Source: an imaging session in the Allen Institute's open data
# A motor cortex cell that fired after its reward more than for it

One cell in a mouse's motor cortex was given control of a water spout. When the cell brightened, the spout moved toward the mouth. Within minutes the success rate climbed from 42% to 97%, which looks like fast learning.

The cell, however, had hardly changed. It was more than twice as active just after the water came, when its activity earned nothing, as while the spout was waiting on it. It belonged to a group of cells that burst together when the mouse began to lick, with or without water. The rise in success came from a lowered threshold. This session therefore shows a patch of motor cortex following its own pattern while connected to a machine that asked little of it.

## The circuit and the task

The upper layers of motor cortex combine input from sensory cortex, thalamus and other frontal areas, and pass the result to deeper cells that project to the brainstem and spinal cord. A brain–computer interface tests how flexible this circuit is, because the experimenter decides which neuron matters. In other work, rats rewarded for the firing of one motor cortex neuron raised that firing in blocks lasting about 11 minutes (Scientific Reports, 2020, PMC7672061).

Here a five-month-old male mouse was head-fixed under a two-photon microscope. Nineteen hand-picked sites, 125 µm deep in primary motor cortex, were measured about 19 times a second. The mouse carried the red calcium indicator jRGECO1a, which in these lines labels cortical pyramidal neurons. It had also received a virus aimed at the locus coeruleus, the source of cortical noradrenaline.

The records do not say which label was read out, and the listed laser wavelength better suits a green indicator. Most sites were about the size of a small cell body, near 10 µm across, and several had large transients of their own. I therefore treat them as neurons at the top of layer 2/3, although the smallest could be dendrites. That identity is an inference, and nothing below should be taken as a measurement of noradrenaline.

Each trial began with the spout withdrawn and a tone. Whenever the chosen cell, called the conditioned cell, exceeded a brightness threshold, the spout stepped forward about 0.35 s later, faster for a brighter cell. Nine steps, some 6 mm, had to be completed within 10 s. A lick then released water. The other 18 cells, called its neighbours, had no control over the spout.

There were 12 complete trials with a high threshold, followed by 73 trials over almost 12 minutes with a lower one. Numbers refer to this second block unless stated otherwise. Response sizes are changes in fluorescence as a percentage of the resting level.

## The cells share half of their activity

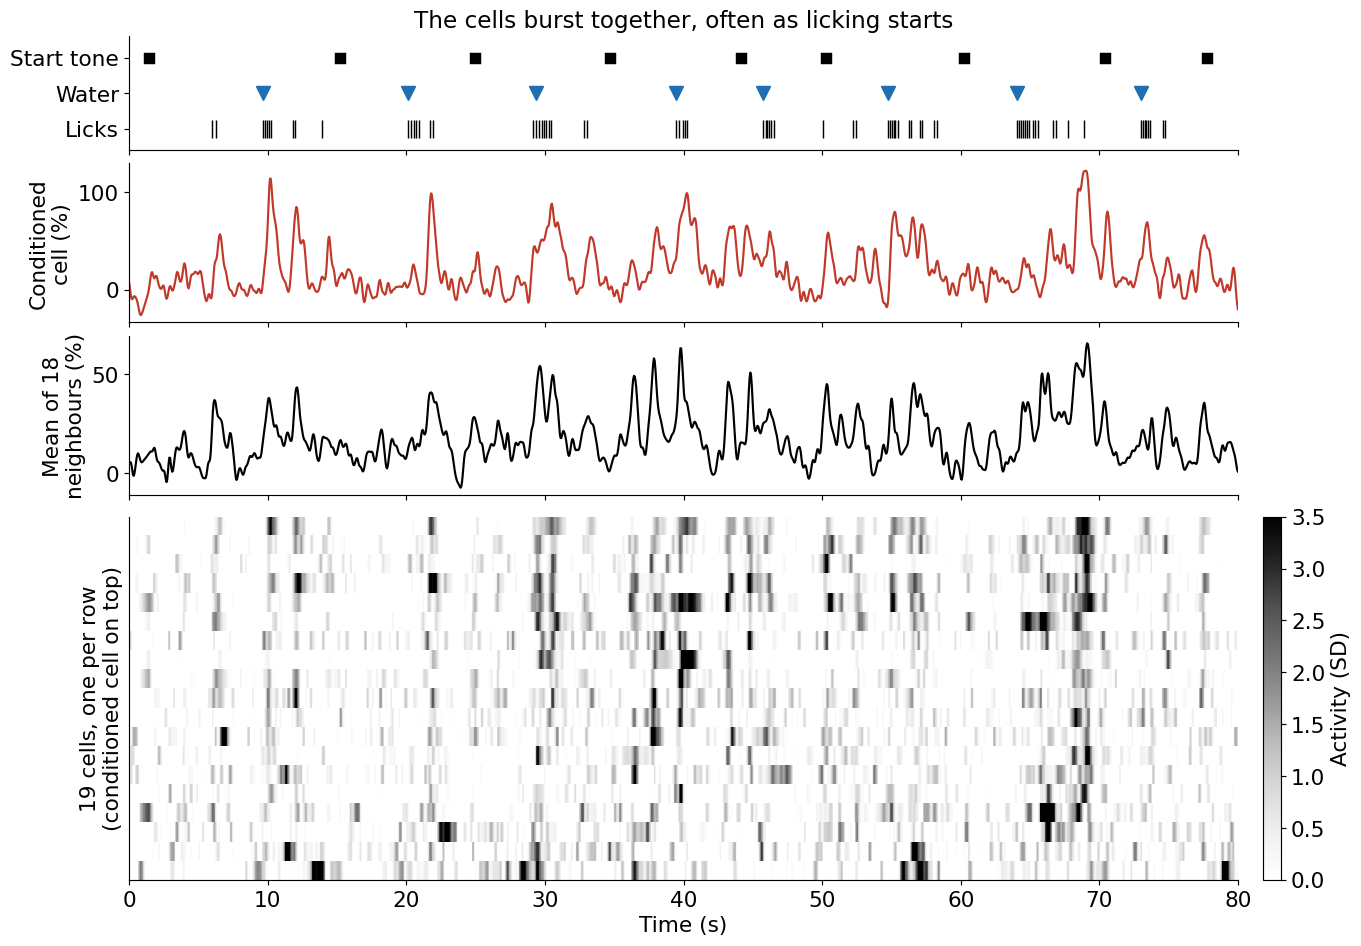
The figure shows 80 s of the session. Dark vertical stripes mark moments when many cells were active at once. Such bursts occurred 125 times, or about 11 per minute. Cells with the same activity but independent timing would have produced about four in the whole block. A typical burst lasted 0.8 s and lifted 10 of the 19 cells more than one standard deviation above their means.

All 171 pairs of cells were positively correlated. The median correlation was 0.24, or 0.46 once the considerable measurement noise is discounted. One common signal accounted for half of the variation that was not noise. The conditioned cell was firmly part of it: its neighbours predicted 44% of its variation in held-out stretches of the recording.

Large events in single cells, meaning transients at least five times the noise, were much rarer. The median cell had 3.2 per minute, with a range from 0.4 to 11. Three cells produced 44% of all events, and the conditioned cell produced the most. Its typical event was a 73% rise. Events in most cells fell by half in roughly 0.2 s, close to the 0.11–0.18 s reported for this indicator in transgenic mice (PLoS One, 2018, PMC6181368). Smaller events were surely missed, particularly in the noisiest cells.

The likely mechanism is a common input that raises the excitability of the whole patch, with each cell occasionally adding a strong volley of its own. Stray light from surrounding axons and dendrites probably inflates the sharing, by an amount that could not be measured. Still, no pair behaved like one cell recorded twice, as the highest noise-corrected correlation was 0.83. The coupling was also nearly the same when the brain was stillest as when it moved most.

## Seventeen of 19 cells brighten with licking, and none with the tone

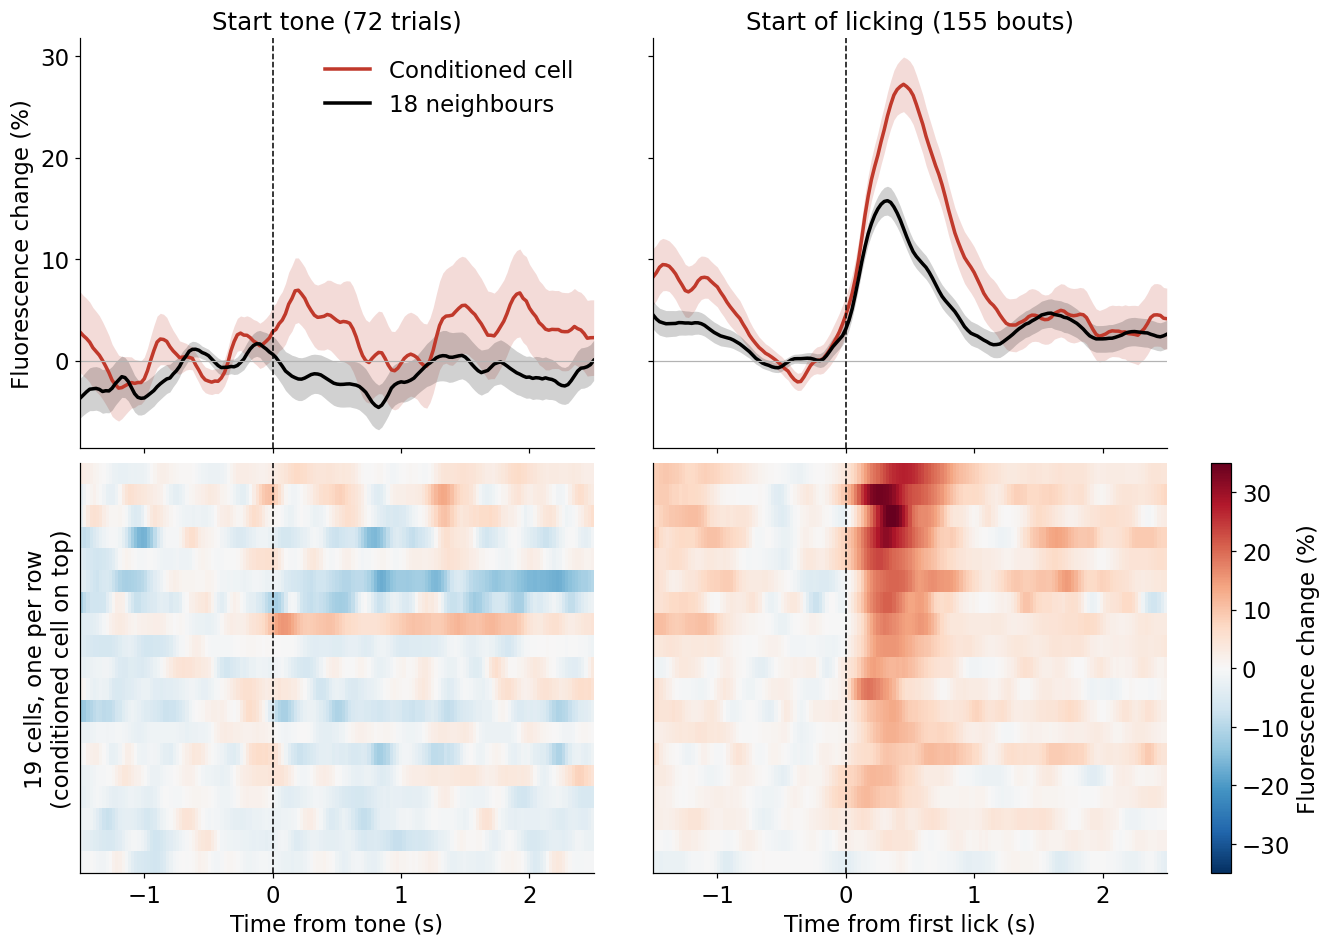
The mouse licked in 155 bouts, each preceded by at least a second without a recorded touch of the spout. At the start of a bout, 17 of the 19 cells brightened more than chance timing would allow, and none dimmed. Averaged from 0.1 to 0.7 s after the first lick, the conditioned cell rose by about 21% and its neighbours by 12%. The neighbours rose on 83% of bouts, and on 10 of the 11 bouts in the earlier block.

The response was brief. The neighbours reached half of their peak about 0.1 s after tongue contact, peaked at 0.3 s and were back to half by 0.7 s. The conditioned cell peaked slightly later, at 0.45 s. Most of the rise followed contact, but the indicator's delay and the uncertainty in timing leave open whether these cells help start the movement or report it. Each cell had its own consistent response size: the pattern across cells in alternate bouts agreed with a correlation of 0.84.

The tone, which announced that activity could now earn water, drove no cell reliably. The conditioned cell changed by 5 ± 3% and its neighbours by −2 ± 2% (mean and standard error). Two cells responded to neither tone nor licking, although one had clear transients at other times.

Licking can shake the brain, but the tissue typically moved only about 0.4 µm sideways. Allowing for this motion and for changes in depth, measured once a second, left about 85% of the rise intact. Background glow is harder to exclude and may account for some of the 17. In seven cells, including the conditioned one, large transients still clustered at the start of licking after the common signal was subtracted.

Of the 125 bursts, 63% lay close to a lick, against 39% expected by chance, and lick timing predicted only about a tenth of the moment-to-moment activity. The 46 bursts without a recorded lick were just as large and favoured much the same cells. But only about eight occurred when a lick was sure to register. The rest came before the spout had arrived, or in the second between trials when licks were not logged, so unseen licking could lie behind most of them.

Movement-related activity is known to be widespread in the mouse brain and strong in motor regions (Nature Neuroscience, 2025, PMC12779545). My guess is that these cells follow the onset of a broader action, involving jaw, forelimbs or posture, of which tongue contact is the only part measured here. A brief rise in arousal would fit too. Noradrenergic and cholinergic axons across the cortex track pupil size and bouts of movement (eLife, 2023, PMC10238096).

## The burst needs no water, and starts earlier after a long pause

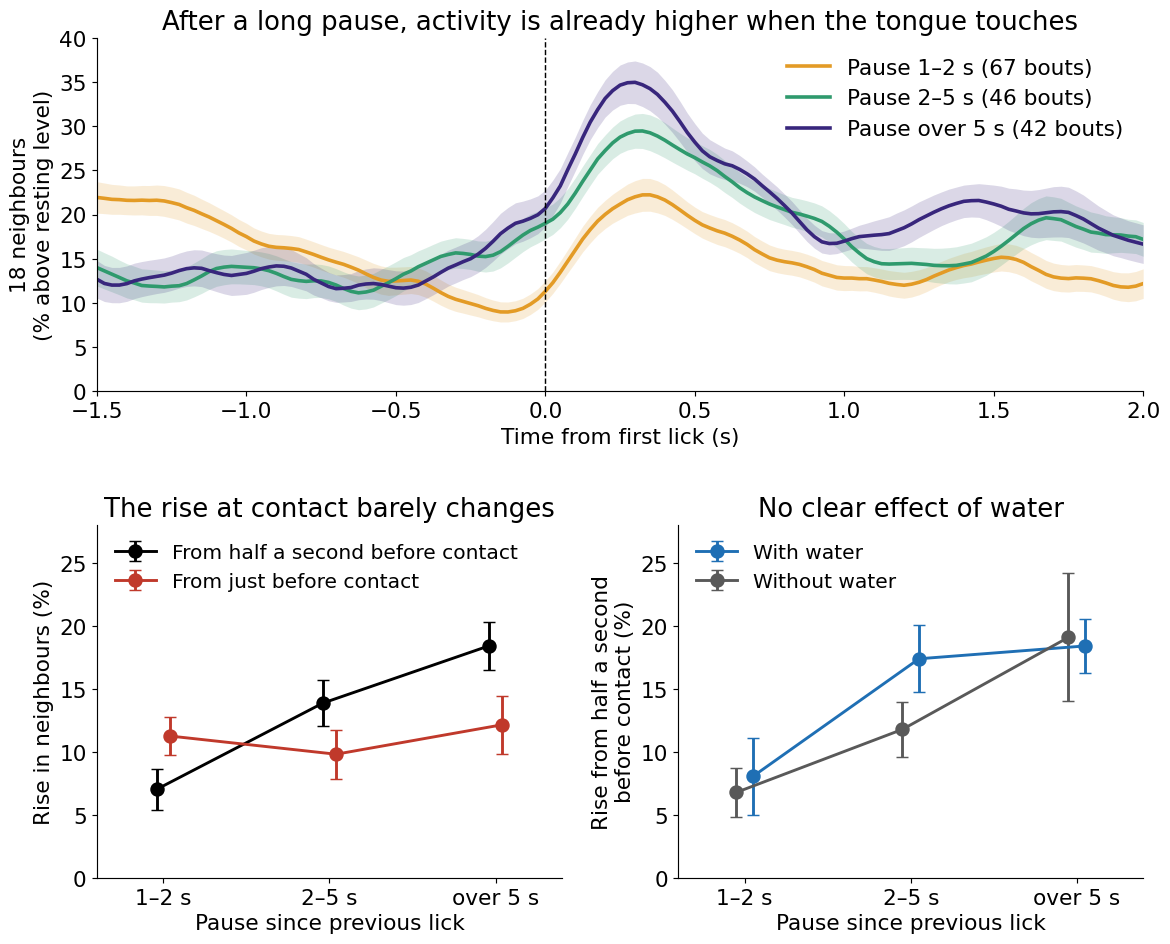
At first sight the cells seem to signal reward. The neighbours rose by 16% when the first lick of a bout released water, and by only 10% in dry bouts. But rewarded bouts came after longer pauses in licking, a median of 4.5 s against 1.7 s, and activity climbed higher after longer pauses.

Measured from about half a second before contact, the neighbours rose by 7% after a pause of 1–2 s, by 14% after 2–5 s and by 18% after more than 5 s. The conditioned cell followed the same course, at 14%, 25% and 30%. The trend held separately within rewarded and dry bouts, although the pause explained only about a sixth of the neighbours' variation between bouts.

Most of this difference was in place before the tongue touched. After short pauses the neighbours were still falling from the previous bout, while after long ones they had already begun to climb. Just before contact they stood 9% above rest in the first case and 18% in the second. From there they rose by nearly the same amount, 11%, 10% and 12% for the three lengths of pause.

The cells therefore seem to add a fairly constant response at contact to whatever came before. The early climb probably belongs to the spout's approach. All 42 of the longest pauses ended with a trial's first contact, whereas 50 of the 67 shortest came after the water. The climb could reflect preparation, licks that fell short, or the very activity that pulled the spout in.

At equal pauses and times in the session, water added only about 1 point (95% confidence interval −3 to 6). That leaves room for a modest reward signal but gives no clear evidence of one. After pauses longer than 2 s, the conditioned cell rose by about 27% whether or not water came. Even a single dry lick was accompanied by a 15% rise in that cell.

Two cells stayed about 25% above baseline 1–2 s into rewarded bouts, but not dry ones. They might follow taste or swallowing, but they were picked out after the fact, and longer licking could also explain the difference.

## The conditioned cell was most active when activity no longer counted

Between the tone and the spout's arrival, the only time when it could earn anything, the conditioned cell produced 8.8 large events per minute. In the two seconds after water it produced about 20 per minute, close to the 18 that accompanied licking at other times. Just 37 of its 130 events fell in the useful period. The task itself did not reward the rest, and a trial could not end until the cell had briefly fallen quiet.

A cell under deliberate control should bring the spout in faster after a real tone than after an arbitrary moment. This can be tested by replaying its recorded activity through a model of the spout, which matches held-out arrival times with a typical error of 0.14 s. Started at the real tones, the replay succeeded on 96% of trials with a median of 3.1 s. Started at arbitrary moments, it succeeded on 95% with a median of 2.8 s. The arbitrary starts benefit from lick-related bursts, but the tone brought no comparable activity.

Nor did the cell become more active with practice. Its event rate stayed between 10 and 13 per minute in successive parts of the first 65 trials, and then fell. The spout's median arrival time was 2.1 s in the first 18 trials and 3.1–3.5 s in trials 37 to 65.

Relative to the moment just before the tone, the cell's response did grow from zero in the first half to about 10% in the second. The trend was weak (rank correlation 0.24, p = 0.04) and was one of several examined. It arose because the cell became quieter before the tone, while its level in the 1.5 s afterwards stayed the same.

## A lower threshold explains the jump in success

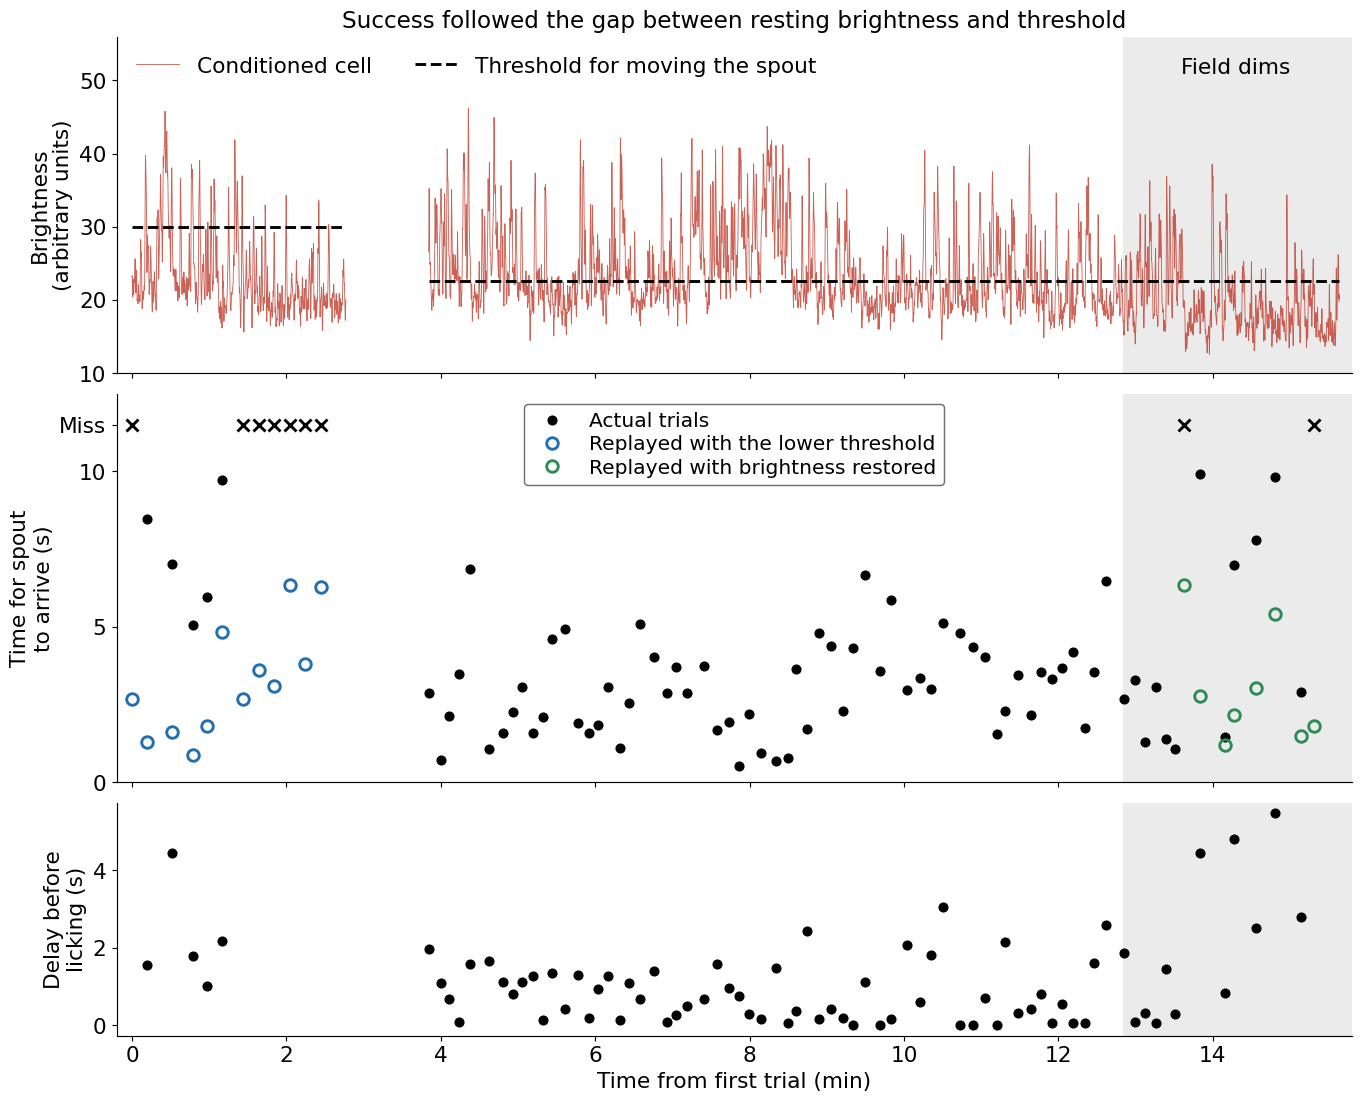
Under the first threshold the mouse earned water on 5 of 12 trials. It ended with six misses in a row, during which the conditioned cell was much quieter. The threshold was then lowered by 24%, and the mouse succeeded on 71 of 73. The cell's mean brightness was nearly identical in the two blocks, at 23.5 and 24.2 units, leaving aside the late dimming described below. It exceeded the original threshold 16% and 19% of the time.

Exchanging the thresholds exchanges the results. The activity from the poor first block, replayed with the lower threshold, succeeds on all 12 trials in a median of 2.9 s. The activity from the successful second block, replayed with the original threshold, succeeds on only 53%, or 61% before the dimming.

The new threshold lay less than one standard deviation of measurement noise above the cell's resting brightness. Upward flickers moved the spout, and downward flickers did not move it back. Success required an average of 0.9 steps per second. While the cell showed no discernible transient, the spout advanced at 0.14 steps per second under the first threshold and at 1.8 under the second. A cell that looked quiet was now moving the spout twice as fast as necessary.

Real activity still helped. Successful trials containing a large event took a median of 2.3 s, against 3.7 s for those without. But 28 of the 71 rewards followed no large event, and 11 followed nothing even three times the noise. Undetected spikes may have contributed to these.

This suggests a reason for the lack of learning, although it remains a guess. Reinforcement can strengthen a pattern of activity only if outcomes depend on it. Here water came on nearly every trial, a burst saved little more than a second, and the cell's most dependable activity came after the outcome was settled.

## When the image dimmed and the cell quietened, the task became hard again

About nine minutes into the second block, all 19 cells dimmed within seconds, by a median of 15%. Bright and faint cells lost similar absolute amounts, and the noise did not shrink as it should with less light. That points to a shift in the detector's zero level. Together with a further decline of its own, it left the conditioned cell's resting brightness 22% below its earlier level. The threshold stayed where it was.

During quiet periods the spout now advanced only 0.5 steps per second, too slowly to arrive in time. For six trials the cell was active enough to keep arrivals fast. Then its large events fell from about 12 to about 5 per minute. The last eight trials included both misses of the block and, counting those as 10 s, took a median of 8.8 s against 3.0 s before. Replayed with the resting brightness fully restored, all eight succeed, in a median of 2.5 s. Undoing only the drop shared by all cells also rescues all eight, in 4.6 s.

The mouse changed too. Its delay between the spout's arrival and the collecting lick grew from a median of 0.7 s to 3.6 s, although it licked nearly as much per reward. Dimming cannot directly slow a tongue. The mouse may have been sated, or it may have stopped attending to a spout that had become slow. In the two minutes that remained, the cell did not raise its activity to meet the harder task.

## What this session adds

In this one mouse, a small, selected group of cells in superficial motor cortex was dominated by brief shared bursts. Nearly all of them brightened at the start of licking, whether or not water came. The conditioned cell followed the same pattern as its neighbours.

None of this shows that the cell could not have learned. The task lasted about a quarter of an hour, and the mouse's earlier training is unknown. In other work, mice controlling a cursor with the activity of whole cortical areas rose above chance over days, and were slower when they had to separate areas that were normally correlated (Neuron, 2021, PMC7889580). For a cell as closely tied to its neighbours as this one, the easiest solution would probably have been to launch the whole burst at the tone, perhaps by moving. With water arriving on 97% of trials, the circuit had little reason to find it.

